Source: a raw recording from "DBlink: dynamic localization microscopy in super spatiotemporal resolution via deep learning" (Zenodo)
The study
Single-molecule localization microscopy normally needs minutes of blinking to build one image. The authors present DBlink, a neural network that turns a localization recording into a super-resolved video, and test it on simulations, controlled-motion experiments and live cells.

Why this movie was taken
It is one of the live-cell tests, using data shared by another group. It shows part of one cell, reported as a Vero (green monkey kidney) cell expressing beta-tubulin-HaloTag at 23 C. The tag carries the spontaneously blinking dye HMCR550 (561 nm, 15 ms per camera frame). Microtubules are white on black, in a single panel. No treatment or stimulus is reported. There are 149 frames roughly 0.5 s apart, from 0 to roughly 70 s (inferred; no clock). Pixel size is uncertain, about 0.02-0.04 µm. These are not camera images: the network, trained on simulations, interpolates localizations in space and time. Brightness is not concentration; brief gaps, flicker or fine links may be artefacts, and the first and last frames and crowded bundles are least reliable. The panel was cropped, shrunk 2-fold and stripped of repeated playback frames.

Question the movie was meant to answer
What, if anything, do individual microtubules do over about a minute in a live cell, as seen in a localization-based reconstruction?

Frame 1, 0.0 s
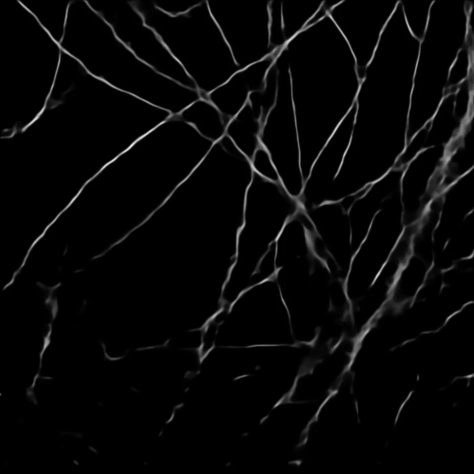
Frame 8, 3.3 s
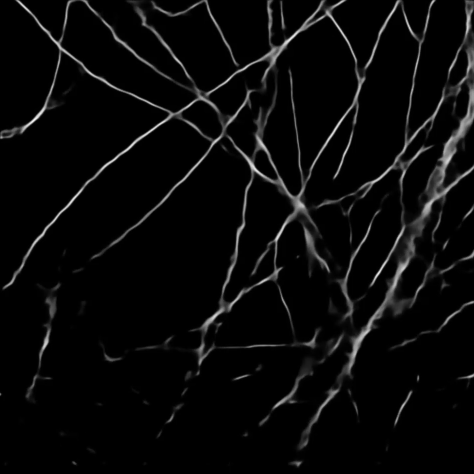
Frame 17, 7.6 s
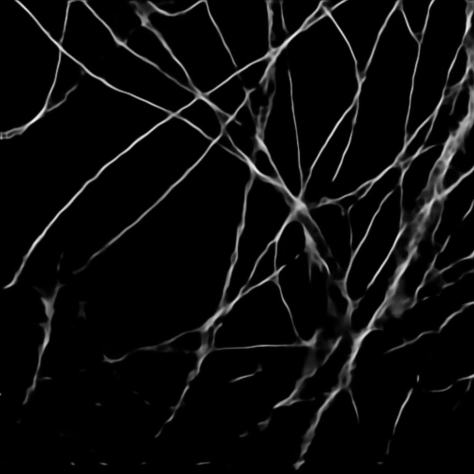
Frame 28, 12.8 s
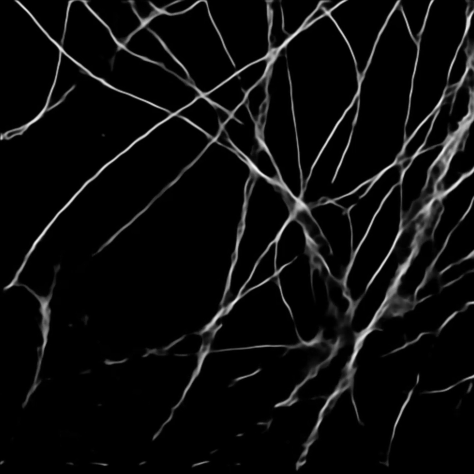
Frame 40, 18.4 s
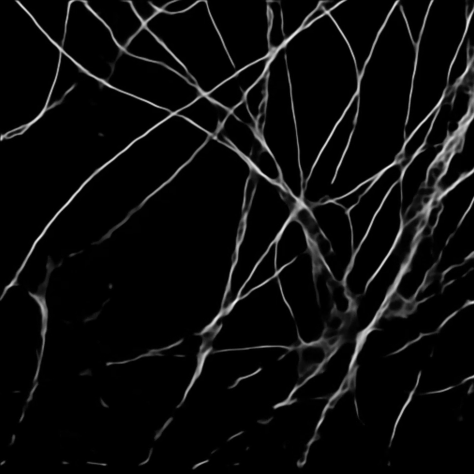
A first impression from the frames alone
One microtubule sweeps sideways, dims while moving, then settles along a course that parallels its neighbour. Seen: the shaft shifts several of its own widths toward a neighbour that barely moves. It is faintest while moving fastest, loses and regains its far part on the displaced line, and then stays put to 70 s. Its resting shape runs nearly parallel to the neighbour. Known: in other kidney epithelial cells, bends relax when pinning points release. Inference: a tether lets go and a loaded bend relaxes, or the shaft is pulled to a new anchoring site. The similar resting course could mean both shafts lie in the same mechanical channel, such as between ER sheets or actin bundles. Dimming with speed is probably spread localizations, so the lost tip need not be depolymerization.

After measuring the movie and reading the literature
One microtubule drifts sideways, speeds up, then settles
In one live cell, one long microtubule drifted sideways for about 20 seconds, sped up, slowed over several seconds and then stayed put; whether it was pulled or a tether let go cannot be told from this reconstructed movie.

What could not be tested comes first. The cause needs raw localizations, inhibitors or a second colour, none of which exist here. The one kinematic test that was possible went against my first preference for pulling over release. All statements rest on one event in one cell.

Seen: the lone shaft moves sideways at 13 of 13 tracked positions, by 9.5-16.5 px, while its neighbour changes by about 2.5 px or less and the field shifts by about 1 px. Every tested profile has a single ridge, whereas artificial mixtures of early and late positions usually show two. Lengthwise sliding of a bent filament fits poorly. The movement is therefore real in the reconstruction.

Its time course is a slow creep, then a roughly two-fold or greater speed-up, then a decay over 6-9 s. A single release at the start fits badly. Creep followed by release fits as well as, or better than, a two-speed drag. The bow flattens and then re-forms, which favours outside forces slightly. Pulling and delayed release both remain open.

The middle of the shaft settles first in all six tracking variants; by peak speed the order is weaker. Seven of 13 positions are then very still, but both ends keep creeping. The part beyond the crossing and the upper strand also shift. Only 3 of 6 strand levels keep time with the shaft, so a single connected unit is an inference with contrary evidence.

The parallel-course idea is only half right: the two shafts become slightly better aligned but curve in opposite directions in all five frames fitted. A shared channel is not supported.

Dimming goes with speed: r is -0.88 or stronger at 12 of 13 positions, and the neighbour does not dim. Output falls more than width grows, so low network confidence is as likely as simple spreading. A tilt out of focus cannot be excluded in a flat projection. The far part's disappearance needs no disassembly.

Could processing have made this? A 16 px displacement with a bright, continuous first half is unlikely to be invented. The details of the fast phase, the settling order and the dimming could be shaped by a network that uses past and future frames, and by video compression and shrinking.

The record does not report the event; the paper was not accessible. The nearest result opened is dynein-driven pinning, bending and release in LLC-PK1 cells (PMC4790857). What remains new is a single, unreplicated lasting sideways shift.

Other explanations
1. Creep, then a tether lets go and the shaft relaxes to a new shape: about 30%. For: creep-plus-exponential is the best or near-best fit; tail of 6-9 s. Against: the bow re-forms. Against the simplest version (one release at the start): worse than ramp-and-stop at 13 of 13 positions at every smoothing tested. Delayed release without creep beats the ramp at only 3-7 of 13.

2. Local flow or an organelle carrying this stretch: about 15%. For: upper strand and the part beyond the crossing move too. Against: the neighbour 45-65 px away hardly moves.

3. A faster real jump smeared by the network, which uses past and future frames: about 7% for the late fast phase. It is dimmest there, and smoothing of 1-2 s slightly improves the fits. The early creep is bright and continuous.

4. Two static microtubules blinking in turn: about 3%. The refuting pattern was not seen in the reconstruction, but raw localizations were not available.

5. Lengthwise sliding of a bent filament: unlikely. Best slide leaves 3.9-9.1 px RMS versus 1.4-2.5 px for sideways translation; no marks on the lattice, so added sliding is not excluded.

6. Stage drift: excluded (about 1 px).

7. Shared mechanical channel with the neighbour: about 3%; opposite curvature, and no ER or actin channel to test it.

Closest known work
Nearest, opened: PMC4790857, LLC-PK1 epithelial cells. Microtubules are transported by dynein against transient pinning points (typically 20-40 s), bend, and relax on release. Same: tens of seconds, local holding and release. Differs: lengthwise transport and local bends whose original shape returns; here a long stretch moves sideways and stays. Left as new: only one example of a lasting sideways shift with mid-shaft-first settling.

Opened, passages: PMC11572716, microtubules enclosed in an elastic actin medium; after magnetic force is removed the complex recoils fast, then slows. Differs: imposed force, whole complex, fast first.

Opened, passages: PMC13445595, describes DBlink; no such event in what was read.

Abstracts only, not opened: PMC8896832, cortical dynein moves microtubules in Drosophila nurse cells; PMC7759381, microtubules, ER and F-actin co-move in frog egg extract.

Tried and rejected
- My own draft claim of an abrupt stop arguing against release: withdrawn. Speed takes 5.7-9.5 s to fall to a tenth, and creep-then-exponential fits as well or better.
- My own draft claim that the whole strand moved with the shaft: narrowed to the upper 3 of 6 levels.
- Single immediate exponential relaxation: worst of the models.
- Two-position blinking: no double ridges; mixtures give them.
- Lengthwise sliding: poor fit.
- Drift: about 1 px. General dimming: neighbour shows none.
- Parallel channel: opposite curvature.
- Invalid measurements: frame differences in a check overflowed (redone); fixed-window strand centroids in a check mixed strands (redone).
- ER and mitochondria movies: no comparable filament.

